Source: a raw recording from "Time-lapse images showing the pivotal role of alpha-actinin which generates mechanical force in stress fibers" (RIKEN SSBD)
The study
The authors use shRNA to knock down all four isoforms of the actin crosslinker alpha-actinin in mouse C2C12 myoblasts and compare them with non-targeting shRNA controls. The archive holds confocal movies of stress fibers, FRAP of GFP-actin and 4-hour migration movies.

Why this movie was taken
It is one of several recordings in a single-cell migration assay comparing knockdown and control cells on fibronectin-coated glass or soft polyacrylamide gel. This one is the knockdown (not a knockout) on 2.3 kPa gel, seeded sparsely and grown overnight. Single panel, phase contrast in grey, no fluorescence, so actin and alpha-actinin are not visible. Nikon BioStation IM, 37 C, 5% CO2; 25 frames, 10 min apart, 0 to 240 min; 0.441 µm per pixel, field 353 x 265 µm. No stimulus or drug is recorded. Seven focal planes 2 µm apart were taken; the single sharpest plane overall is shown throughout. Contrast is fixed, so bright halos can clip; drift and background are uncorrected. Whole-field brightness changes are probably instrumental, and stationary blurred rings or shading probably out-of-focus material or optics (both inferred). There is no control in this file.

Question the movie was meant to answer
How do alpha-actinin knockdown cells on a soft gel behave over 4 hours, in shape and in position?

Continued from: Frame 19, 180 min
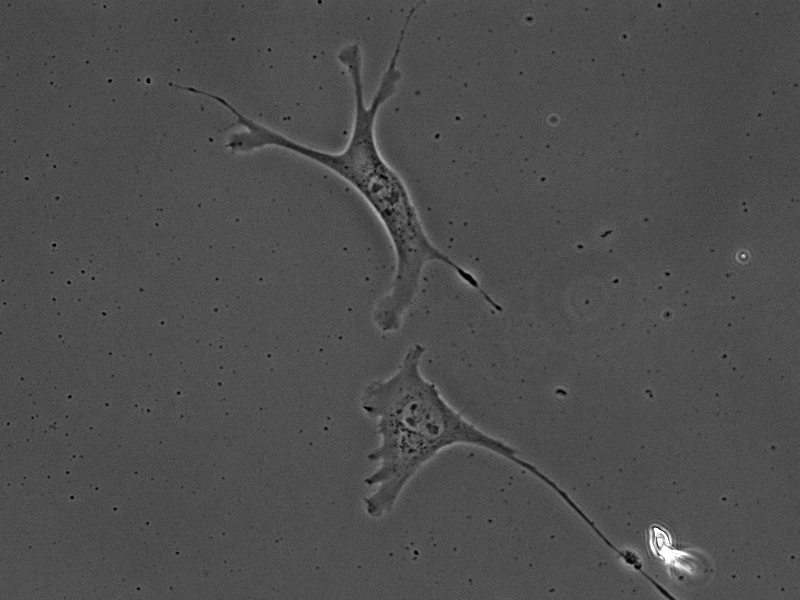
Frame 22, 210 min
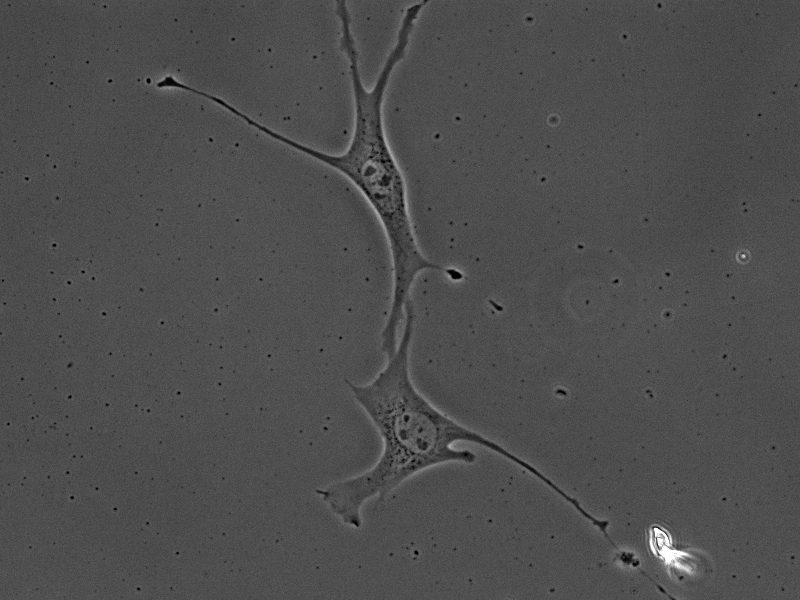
The sisters have reconnected: their facing protrusions grew together by 200 min and now run side by side. The lower daughter did most of the reaching, widening its lobe toward its sister by 190 min and then stretching it into a slim arm, while the upper daughter's foot narrowed, flared and narrowed again. A gap still separates the two arms along part of their length, so they are overlapping or adhering, perhaps through cadherins, rather than clearly fused.

The upper daughter's old tail snapped by 190 min, its tip left fixed on the gel and its knob drawn inward. Adhesion thus outlasted the tail itself, probably under myosin II pull. Its second front did not take over: the nucleus moved about 8 µm back toward the fork as two forward arms extended beyond the field.

The lower daughter's ruffled margin has resolved into a foot about 20 µm longer and a spike. Its nucleus moved about 7 µm away from its sister. Its long process has thinned distally, and by 200 min its thicker part ended in a small flap short of the lodged debris. A thin thread still runs on past the debris, so cytoplasm has probably drawn back without the process detaching.

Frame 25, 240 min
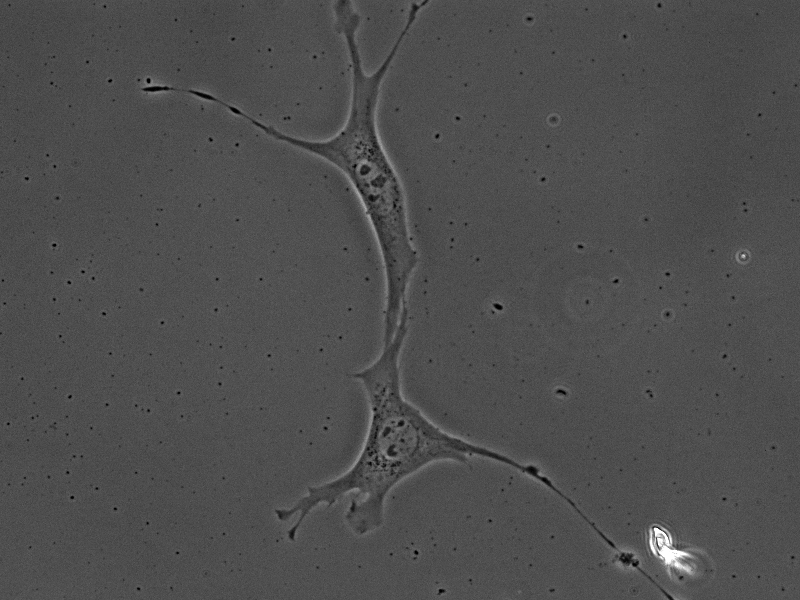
The sisters stay joined while each keeps protruding, so neither has settled into steady migration. Their facing arms remain side by side and the slit between them has narrowed but persists, fitting cell-cell adhesion or overlap better than fusion.

The upper daughter absorbed its tail knob by 220 min and then nearly all the remaining spike, probably by myosin II retraction. Ruffles bloomed on one forward arm, then the other, then the first again, suggesting Rac-driven fronts in competition, and its nucleus stayed put. Its side process lengthened by about 15 µm, then partly retracted and beaded.

The lower daughter's nucleus moved about 9 µm farther from its long process. Its foot advanced about 18 µm while thinning into a fork, and a new lobe opened beside it. The long process refilled distally by 230 min before a bulb gathered nearer the body, so it remains a live, attached process whose cytoplasm shifts back and forth.

The knockdown cells divided, polarised and moved, but direction kept lapsing; whether alpha-actinin loss explains that requires controls.

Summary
Crawling myoblasts combine actin-driven protrusion, integrin grip on fibronectin and myosin II contraction. Alpha-actinin crosslinks actin bundles and helps tie them to adhesions. This single knockdown cell began highly branched, pushing out and losing small protrusions with little body movement (0–30 min). It lost its nucleoli by 30 min, probably in prophase, lost its nuclear outline by 40 min and showed a probable metaphase plate at 50 min. Two daughters were present by 60 min, and they respread within another 10 min along processes retained through division.

From 90 min the upper daughter polarised along an inherited process, moving about 55 µm by 140 min, while its sister moved about 20 µm. The thread between them was last clearly seen at 130 min, so abscission was probably complete by 140 min, and a bead that may be the midbody remnant stayed with the lower daughter. The upper daughter then slowed as several fronts competed, and its old tail snapped by 190 min. The lower daughter kept creeping away from its long process, which stayed attached. By 200 min the sisters had touched again, and they stayed joined to 240 min.

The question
The movie answers this partly. It shows shape and position clearly for one lineage: cells stayed thin-armed and branched, except during partial mitotic rounding (50 min), and protrusions were active but short-lived. The mother's body barely moved (0–50 min). At 240 min the daughters' nuclei lay roughly 83 µm and 56 µm from the mother's starting nucleus, and about 115 µm from each other. Movement came in bouts, best seen in the upper daughter between 90 and 140 min, with little net gain later.

The movie cannot show whether these traits come from alpha-actinin loss or the soft gel, as it contains no control or stiff substrate. In two control recordings on the same gel, cells also carry very long tails and ruffled lobes. One control cell divided, kept its tail, respread along it, and parted from its sister roughly 70–80 min after cleavage. Those features are therefore not special to the knockdown, but two controls are too few to compare branching or speed. Division also confounds the migration measurement, and knockdown was not verified in this cell.

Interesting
1. The mother kept long processes through mitosis, and daughters respread and migrated along them. In other cells, retraction fibres guide daughters back into the mother's footprint [PMC7614879]; here they may also set post-mitotic direction. I am confident of the reuse, less so of its causal role. Cut the processes by laser at metaphase and compare daughters' paths; image integrins and residual actin.

2. The sisters' bridge thinned to a beaded thread as they crawled apart, and was lost about 80 min after cleavage. Traction may help end abscission, or may simply tear the thread; in HeLa cells, bridge tension instead delays it [PMC9730121]. In another knockdown recording, a beaded thread lasted at least 100 min, so timing varies. Confidence is moderate to low. Label tubulin, CEP55 and CHMP4B, then vary traction with gel stiffness or mild myosin inhibition.

3. The sisters reached back and their arms lay side by side from 200 min, with a persistent slit. This could be cadherin adhesion, guidance by deposited matrix or membrane, or chance. Contact is clear; attraction is speculative. Label each sister's membrane and N-cadherin or M-cadherin, test cadherin blockade, and compare sister re-contact rates with those of unrelated pairs at equal distance.

